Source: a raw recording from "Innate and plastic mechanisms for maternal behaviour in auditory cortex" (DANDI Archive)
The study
The authors image calcium in excitatory or inhibitory neurons of the auditory cortex of female mice while playing pure tones, recorded pup distress calls, or calls morphed in tempo. They ask how much cortical sensitivity to pup calls is innate, and how experience with pups and oxytocin shape it.

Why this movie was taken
It is one of many recordings, made at several stages of co-housing (baseline, before, at and after first retrieval) to compare responses over time. Mouse NV25 (C57BL/6) is a virgin female co-housed with a mother and litter, imaged 24 h after she first retrieved pups. Two-photon imaging in vivo of a calcium indicator (type not recorded) in inhibitory neurons; a cell brightens as calcium rises with firing. The session name lists calls j1a and j3a (non-prototypical) and p26 (prototypical, with the most common interval between syllables); sound times are not stored. One grey panel, 59.14 s, about 3.9 frames per second, excerpted from raw frames 257-490 of 1220. Running mean of 3 frames (0.8 s) and light smoothing, so brief events are blurred; fixed contrast. No motion or bleaching correction; scale not recorded; the view may be rotated or mirrored. The excerpt was not chosen for its content and may be uneventful.

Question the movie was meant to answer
Do inhibitory neurons change in calcium signal while pup calls are played, and which cells, when and how strongly?

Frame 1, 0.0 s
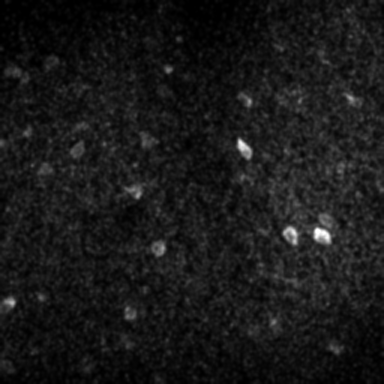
The auditory cortex holds its excitatory cells in check with a sparse population of GABA-releasing interneurons, and these are the cells carrying the calcium indicator here. When such a neuron fires, calcium enters through voltage-gated channels, binds the indicator and brightens the cell, then is pumped out and buffered over the following second or so. In other work, sound drives both thalamic and local excitation onto many interneurons, and their inhibition shapes the timing and selectivity of excitatory responses. This mouse retrieved pups for the first time a day earlier, so the recording asks which inhibitory cells follow calls of prototypical or altered tempo.

At this moment about two dozen somata stand out, scattered and well separated, as expected for interneurons. Several, including one of the brightest pair, form rings around a darker centre, which fits an indicator kept out of the nucleus. That pair and a spindle-shaped neuron nearby far outshine the rest, while a third cell touching the pair's brighter member stays dim. These bright cells may be firing, but a single frame cannot separate high calcium from strong indicator expression or better focus. The faint haze between somata probably comes from fine dendrites and axons. Changes over time will have to identify activity.

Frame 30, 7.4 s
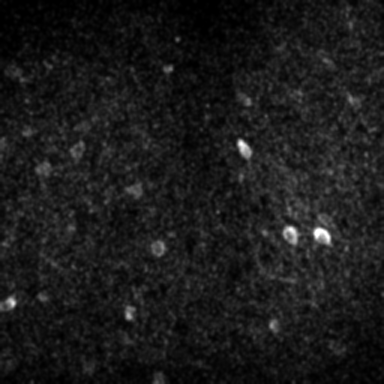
One small interneuron probably fired three short bursts, and a second interneuron rose more weakly at about the same times. The first cell, some distance from the bright pair on the side away from the dim touching cell, was barely visible at the start. It rose about fourfold by 1.3 s, fell to roughly half that height by 2.6 s and brightened again by 3.3 to 3.6 s. It was dim at 5 to 6 s, then made a smaller rise at 6.7 s. Each burst would let calcium in quickly, and pumps and buffers would then clear it over one to two seconds; the incomplete fall at 2.6 s suggests the second burst arrived before clearance had finished. The pair, the spindle-shaped neuron and the round cell kept their outlines, which argues against a focus shift.

The second interneuron, well separated on the bursting cell's side of the field, nearly doubled between 1 and 4 s, dimmed by 5.4 s and rose again at 6.7 s. Shared input could explain the overlap, whether sound-driven or spontaneous; without sound times these cannot be separated.

The pair and the spindle-shaped neuron stayed bright throughout, so their brightness more likely reflects strong expression or raised resting calcium than a passing burst, although their brightest parts reach the display limit.

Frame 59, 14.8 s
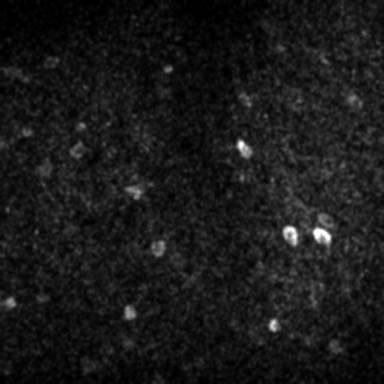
The small interneuron that burst earlier became active again, and at the second flare other interneurons rose with it. It was almost lost in the background at 8.7 s, shone strongly from 10.0 s to a peak near 10.5 s, and faded through 11.3 s to a dim level by 12.8 s. It then peaked again at 14.3 s and had just begun to fall by 14.8 s. Each rise probably reflects a burst that loaded the soma with calcium, followed by clearance over one to two seconds.

At 14.3 to 14.8 s the second interneuron roughly doubled, and a small cell beside an oval soma on the far side of the field flared from near background. The pair, the round cell and the spindle-shaped neuron kept their outlines, so focus is a poor explanation for the joint rise. Shared input probably reached these few cells, but most others did not join in, and no call can be assigned.

The edge interneuron did something different: it nearly doubled at 7.9 s, while the bursting cell was fading, and returned to its usual level within about a second. A star-shaped neuron brightened by less than half after 11.3 s and had faded back by 14.8 s, too weakly to call a burst.

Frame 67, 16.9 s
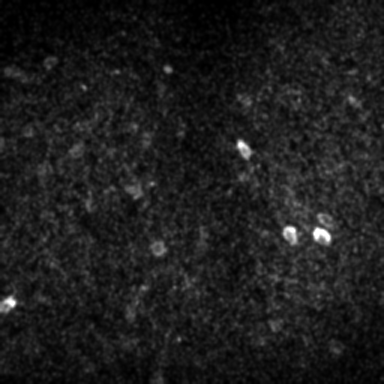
The joint calcium rise cleared first, and then the tissue probably shifted slightly in depth, so only the later brightness changes are suspect. The repeatedly bright small interneuron, the second interneuron and the small cell beside the oval soma all faded from 14.8 s. The first two were back near their levels before the flare by 15.9 s, as calcium clearance would predict.

Outlines began to change around 16.1 s. The second interneuron's compact soma gave way to a streaky, process-like outline by 16.6 s. The round cell went from a partly filled profile to a clean ring, and new fine processes appeared near the star-shaped neuron. Calcium alone would not redraw these outlines.

The edge interneuron brightened sharply between 16.1 and 16.6 s, to about twice its usual level by 16.9 s, while the faint haze of neurites rose on its side of the field. It may have burst, as its similar rise at 7.9 s suggests, but its profile also enlarged, so it may have moved into focus. The bright pair changed little, but strongly labelled cells may tolerate small shifts.

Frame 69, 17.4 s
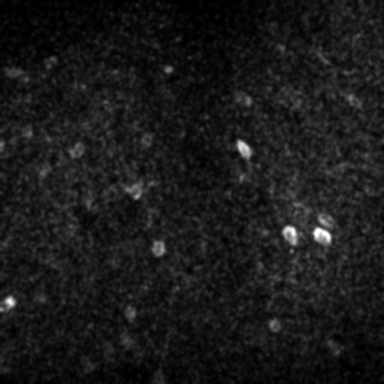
The imaged plane is probably returning toward its earlier depth, so the tissue is moving back rather than a group of interneurons firing together. Between 16.9 and 17.4 s the interneuron that had dissolved into a streaky outline regained a compact soma. The round cell went from a clean ring back to a partly filled profile, and the fine processes near the star-shaped neuron faded. A brief movement of the brain, from breathing, licking or a body shift, could do this, but the cause is not recorded.

The repeatedly bright small interneuron recovered in step, from a faint patch to a small ring. Because its return is weak, about a third of the height of its last flare, and coincides with these changes in outline, it cannot be counted as another burst. Its earlier flares were several times stronger than the dim level and came while other outlines held, so they remain good evidence of calcium entry.

The edge interneuron lost about a quarter of its brightness and shrank slightly. Movement out of focus, clearance after a brief burst, or both would fit. The bright pair held nearly steady.

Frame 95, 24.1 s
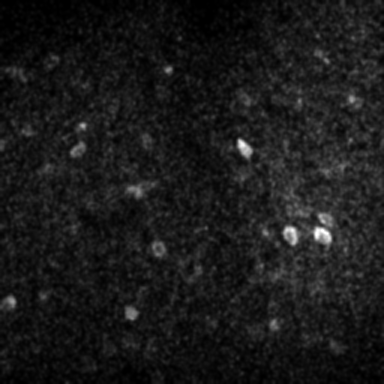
The small interneuron that has repeatedly brightened probably fired another burst, although the tissue also moved slightly as it lit up. It faded from 17.7 s until it was almost lost at 20.7 s, began to rise at 21.3 s, was bright by 21.8 s and peaked near 22.3 s. It was dimmer by 23.0 s and faint by 24.1 s. One member of the bright pair blurred and lost about a third of its signal around 21.5 s, so the plane was not steady. The bursting cell, however, gained about sevenfold and was still bright at 22.5 s, when the pair had sharpened again. Calcium entry therefore explains the flare better than focus.

Other interneurons followed at different times, not as one volley. The small cell near the oval soma rose from 22.0 s, peaked by 23.3 s and was still bright at 24.1 s. The soma that had earlier turned streaky began a slow climb at about 23 s. Successive firing could produce this, but the round cell is again a clean ring, so a depth shift could contribute. The edge interneuron lost most of its earlier rise by 18.4 s and then held level, as expected when calcium clears after a short burst. Without sound times, none can be assigned to a call.

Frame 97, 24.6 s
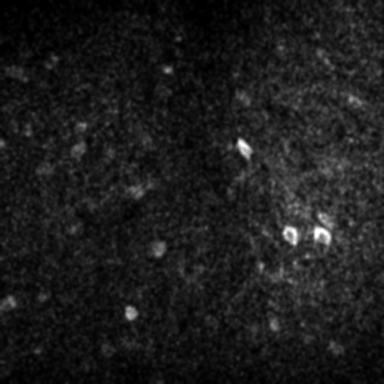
The tissue probably shifted in depth again, carrying the imaged plane through different parts of the interneurons rather than revealing a shared burst. The round cell turned from a clean ring, through a partly filled one at 24.3 s, into a filled disc. This is what a plane leaving the nucleus for the surrounding cytoplasm would produce. The bright pair did the opposite: its brighter member opened into a horseshoe around a dark nucleus, while fine processes and spots appeared beside the pair. Calcium entry would not redraw cells in opposite ways within half a second, but somata centred at different depths would.

The star-shaped neuron, the oval soma and the small cell beside it faded together. The small cell had peaked by 23.3 s, before this shift, so clearance after firing may account for part of its fall. The edge interneuron also dimmed a little. The repeatedly bursting cell stayed faint, with no new burst. The previously streaky soma continued a climb that had begun at about 23 s, also before the shift, so raised calcium there is likely, although the new plane may add to it.

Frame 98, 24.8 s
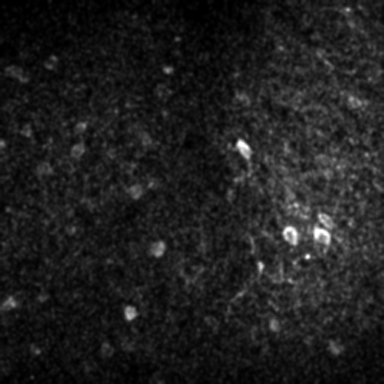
The tissue is probably still displaced in depth, so the imaged plane now cuts through the interneurons' neurites and a different level of their somata. In a quarter of a second, a process became visible leaving one pole of the spindle-shaped neuron. Thin segments and a small wedge-shaped body sharpened beside the bright pair, and a compact spot beneath the pair brightened strongly. The dim cell touching the pair resolved into a clean ring around its nucleus, while the pair kept its open, horseshoe outlines. Structures of several cells sharpening together fit a new optical section better than a shared burst.

The spot is probably a process crossing the plane end-on or a swelling along one. A local calcium rise in that neurite is possible, but its timing with the shift makes it weak evidence of firing. No soma flared on its own: the round cell stayed largely filled and the previously streaky soma stayed compact and bright.

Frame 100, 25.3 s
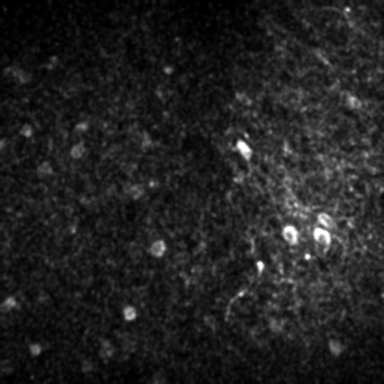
The cortex is probably still moving in depth, and the plane is now reaching the nuclei of some interneurons. The round cell, largely filled at 25.1 s, regained a ring by 25.3 s, and the previously streaky soma opened a darker centre in step. The spindle-shaped neuron's process faded while a spot appeared off its opposite pole.

This is not a simple return to the earlier plane, because the wedge-shaped body grew brighter and the segment beyond it resolved into a curved, beaded neurite. Their alignment suggests one process, perhaps a dendrite or axon with swellings. Calcium entering that neurite could add to its brightness, but movement into focus explains its sharper course more directly.

The dim cell touching the pair brightened while keeping its ring, and a small soma far from the pair became compact and brighter. Firing is possible in both. The repeatedly bursting cell and the star-shaped neuron stayed dim meanwhile, so the interneurons show no common calcium rise that would suggest a shared response.

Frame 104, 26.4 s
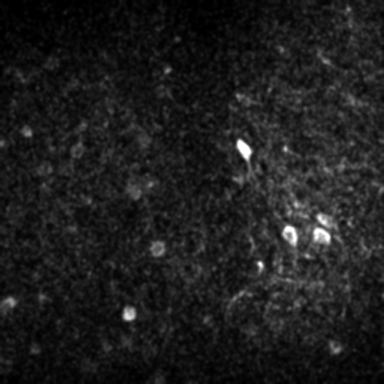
The imaged plane is probably moving again, partly undoing the earlier displacement, and no shared calcium response is evident. Most of the change comes after 25.6 s. The spindle-shaped neuron loses the spot off one pole while the process at its other pole returns by 25.9 s and sharpens into a tapering stalk that seems to fork, probably a primary dendrite. Its soma also looks fuller and brighter; calcium could contribute, but its dendrite coming into focus at the same time favours movement.

Beneath the pair, the compact spot is nearly gone by 26.4 s and the beaded neurite fades. The pair's brighter member loses its trailing limb and closes into a compact body. The round cell thins to a clean ring while the previously streaky soma fills, and such opposite changes fit nuclei at different depths. The dim cell touching the pair also loses its clear ring, which weakens its earlier brightening as evidence of firing. A small soma far from the pair fades after 25.9 s, through calcium clearance or loss of focus.

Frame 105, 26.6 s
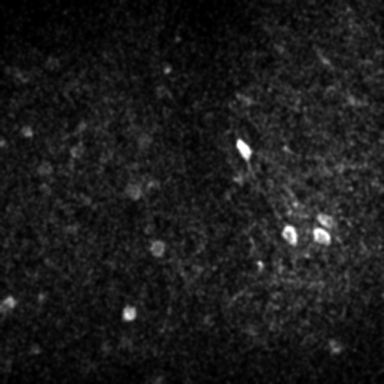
The plane is probably still settling toward its earlier depth, and the interneurons show no new burst. The curved, beaded neurite beneath the pair nearly vanishes, and the wedge-shaped body aligned with it shrinks and dims in step. Their joint fading fits a single process leaving focus, though two processes at the same depth would look similar, and calcium clearance could add to the loss. On the pair's other side, a faint, straight process appears, leading to a small spot, so neurites are being exchanged rather than dimming everywhere.

The dim cell touching the pair loses brightness and shows a darker centre again, probably its nucleus returning to the section. Its recent brightness was therefore at least partly a matter of depth. The pair, spindle-shaped neuron, round cell and previously streaky soma barely change, which suggests that the remaining movement is small and now shows mainly in thin or weakly labelled structures.

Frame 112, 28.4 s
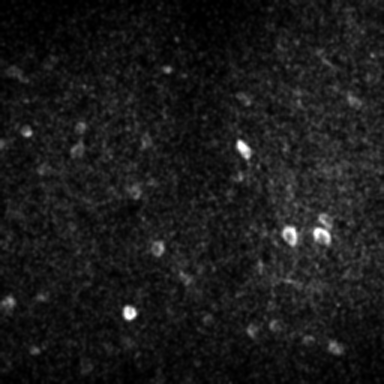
The tissue swings back briefly toward its displaced depth and then nearly recovers, while one interneuron, and perhaps several, load with calcium. At 27.6 s the wedge-shaped body and the curved neurite reappear together, the same structures as at 25.3 s, and both fade by 28.4 s as the other outlines regain their earlier form. A second, smaller movement of the brain would do this, so the settling at 26.6 s was not complete.

The previously streaky soma does not follow that swing. It climbs from 26.6 to 28.2 s, by about 40%, and stays high at 28.4 s after the displaced neurites have gone. A depth artefact should have faded with them, so sustained firing is the better explanation.

Beyond the pair, on the side away from the dim touching cell, several small somata emerge between 26.9 and 27.6 s as faint rings or patches. Some remain at 28.4 s, when the plane has nearly recovered, and the small cell near the oval soma brightens over the same interval. Movement probably brought some of them into view, but a shared calcium rise in a few cells is possible. The spindle-shaped neuron's stalk fades, and the round cell and dim touching cell end with clearer dark nuclei, as the returning plane would produce.

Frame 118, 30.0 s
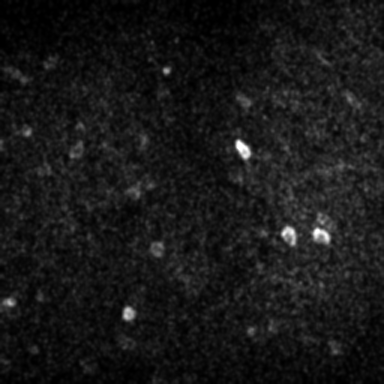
The previously streaky soma reaches the end of a long active period, and its calcium probably begins to clear as the tissue makes another small movement. The cell stays near its peak until about 29.2 s, while the somata and processes around it match the view before the large displacement. Its brightness there is therefore better explained by sustained firing than by focus. It then falls by more than a third through 30.0 s while keeping a compact outline, as pumps and buffers would produce once firing eased.

Other cells share part of this time course. A small soma near the bursting cell, the small cell beside the oval soma and another small soma on that side peak near 28.9 s and then fade. A brief shared drive to a few interneurons is possible.

The later fall is less secure, because the tissue shifts at about 29.7 s. The spindle-shaped neuron brightens and its process shows briefly near 29.2 s, the dim touching cell becomes patchy, the round cell loses its crisp ring, and faint strands appear between that neuron and the pair. The pair stays bright, and the repeatedly bursting cell remains faint.

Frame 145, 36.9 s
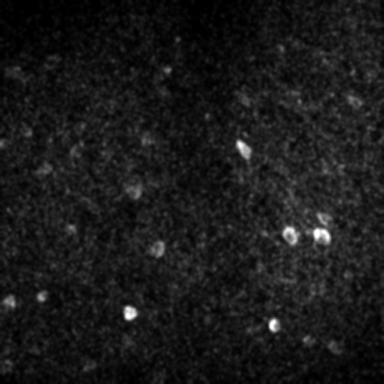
The repeatedly bursting small interneuron probably entered a longer active period, firing again before its calcium had fully cleared. Its soma was faint at 30.0 s, rose by 31.2 s and flared at 32.3 s. It then fell only to about half that height by 34.3 s, rose again by 35.1 s and stayed bright through 36.9 s. Most earlier bursts returned close to background, so this suggests repeated or sustained firing. The round cell kept a ring-like outline through the first flare and the pair stayed bright, though faint processes came and went, so small depth shifts continue.

The previously streaky soma joined it in part. It rose modestly with the first flare at 32.5 s, dimmed to a weak ring by 34.6 s and stayed low while the bursting cell was bright at 35.1 s. It then brightened more than threefold between 35.6 and 36.9 s, while the round cell changed little. A small cell near the edge interneuron also more than tripled in that interval, and another small soma, beyond the round cell, emerged with them. Outlines of the steady cells held, which favours calcium over refocusing. Shared input probably recruited this group, but without sound times it cannot be tied to a call.

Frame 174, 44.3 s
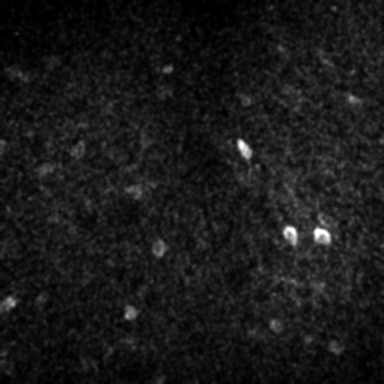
The repeatedly bursting small interneuron probably kept firing until about 42 s and then quietened, ending its longest active period so far. It stayed bright with small dips, dimmed by 43.0 s and was a faint ring by 44.3 s. A soma held bright for several seconds needs calcium to keep entering, because single bursts in this cell earlier faded within one to two seconds. The final fall fits clearance once firing eased.

A second group of interneurons fired together more briefly. The previously streaky soma, the small cell beside the edge interneuron and the small soma beyond the round cell all peaked near 37.1 s and dimmed by 38.5 to 39.2 s. All three rose again to a second peak at 39.9 to 40.2 s. The two smaller cells were faint again by 42.5 s, while the streaky soma declined more slowly. Shared input is the simplest explanation for two matched rises, although the haze of neurites also brightened and outlines changed a little near 40 s, so movement may add to the second.

The edge interneuron rose at 40.5 s and again at 43.0 s, when the others were fading, so it follows its own course. The cells thus form partly coordinated groups rather than one volley.

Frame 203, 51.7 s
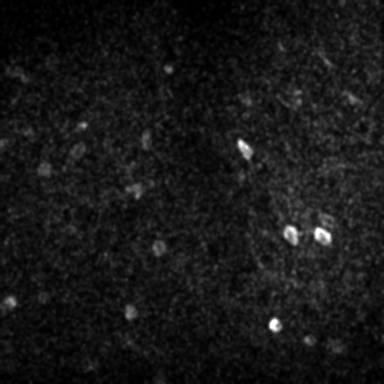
The repeatedly bursting small interneuron probably began another active period, this time building up calcium in steps instead of flaring at once. After its quiet spell it was nearly lost at 45.6 s and still faint at 46.9 s. It showed as a partial ring at 48.1 and 49.2 s, then brightened steeply by 50.4 s and was brightest at 51.7 s. Spikes arriving faster than pumps can clear calcium would produce such a climb. The bright pair and the round cell kept their outlines through the steep phase, so focus alone is unlikely to explain it, though the earliest, faint part could include refocusing.

A small soma beside the bursting cell, and another near the oval soma, rose with it and were clear by 50.4 to 50.7 s. Both are weak, but outlines elsewhere held steady, so they probably share some of its input. The edge interneuron flared alone at 45.1 s, when the bursting cell was quiet. The previously streaky soma dimmed further by 45.6 s and recovered only modestly, so it did not follow the bursting cell's strong rise. The activity involves a few cells in partly separate groups, and no call can be assigned to it.

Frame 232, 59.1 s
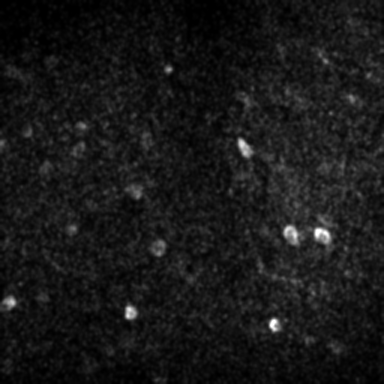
The repeatedly bursting small interneuron cleared its calcium and then probably fired again, this time loading quickly instead of in steps. It fell steeply between 51.7 and 53.0 s, dimmed more slowly to a faint patch at 55.3 s, flared by 56.6 s and stayed bright through 59.1 s. A fast rise held for over two seconds suggests continued spiking. The bright pair kept its outlines, and the round cell its ring, so depth is unlikely to explain the whole cycle, although a neurite sharpening beneath the pair shows some residual movement.

The previously streaky soma brightened through 54.3 s while the bursting cell was fading, then both were bright at the end. Its rise may be calcium entry, but the mismatch argues against one common drive setting both cells' activity. A small soma away from the pair, beyond the round cell, emerged weakly by 59.1 s, through activity or refocusing. The excerpt thus supports sparse, cell-specific firing, but cannot show whether calls drove it.

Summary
Inhibitory interneurons release GABA and control when and how selectively cortical excitatory cells respond to sound. Their firing lets in calcium, which the indicator reports until pumps and buffers clear it. Here activity was sparse. One small interneuron rose and fell repeatedly: around 1.3, 3.3, 6.7 (weaker), 10.5 and 14.3 s, then at 22.3 and 32.3 s. It stayed bright from about 35 to 42 s, climbed in steps to 51.7 s, cleared by 55.8 s and rose again from 56.6 s to the end. These probably reflect bursts, later lengthening into sustained firing.

A second interneuron, the "previously streaky soma", rose weakly with it at 1–4, 6.7, 14.8 and 32.5 s. It climbed on its own from about 23 s to a peak at 28–29 s, and rose again at 37.1, 40.2 and 54.0 s. Small groups fired together: three cells at 14.3 s, and the streaky soma with two small cells at 37.1 and 40 s. The bright pair and spindle-shaped neuron stayed bright throughout. The tissue probably moved in depth at 16–17 s and most strongly at 24.3–28 s, when neurites appeared and nuclei opened or closed, so most brightness changes then are poor evidence of firing.

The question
The movie answers this partly. Inhibitory neurons did change in calcium signal, but whether calls caused it cannot be told, because sound times are missing and no silent period can be identified. The flares show no reliable rhythm that would reveal the sound schedule, and repeated flares also occur in a baseline recording of this mouse made with pure tones. The clearest responder is the repeatedly bursting cell, which rose four- to sevenfold or more from its dim level; 13–15 s and 55.8–59.1 s show this best, with neighbouring outlines steady. The flare at 21.8 s is less clean, because the pair blurred as it began. The previously streaky soma is the second case, rising more than threefold at 35.6–36.9 s. Several small cells flared more weakly, and the edge interneuron rose alone at 7.9 and 45.1 s and more ambiguously at 16.9 s. Most other cells changed little or only with depth. No volley swept the population, and nothing separates prototypical from altered calls.

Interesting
1. The bursting cell moved from brief, separate flares to active periods lasting seconds. This could mean stronger input, a change in brain state or summed responses to closely spaced calls. I am fairly sure of the pattern, not its cause. Aligning motion-corrected traces to sounds over all 1220 frames, with silent trials, would test it.

2. Interneurons fell into partly coordinated groups. A small soma beside the bursting cell tended to rise with it, while the streaky soma tracked a small cell near the field's edge and another beyond the round cell. Shared input or electrical coupling within a subtype could do this, as could shared movement for some events. The co-variation is clear, the cause unknown; subtype staining after imaging, with a calcium-independent reference fluorophore, would help.

3. The previously streaky soma began to climb about a second before the large movement at 24.3 s and stayed high until 29.2 s, after the plane had largely returned. Focus therefore does not explain the whole rise. Behaviour or arousal may have driven this cell and also moved the brain; in other work, transitions to high arousal raised activity in some auditory cortex neurons, including somatostatin interneurons, and lowered it in others (PMC10216262). Confidence is moderate for calcium and low for arousal. Pupil and body tracking would help.

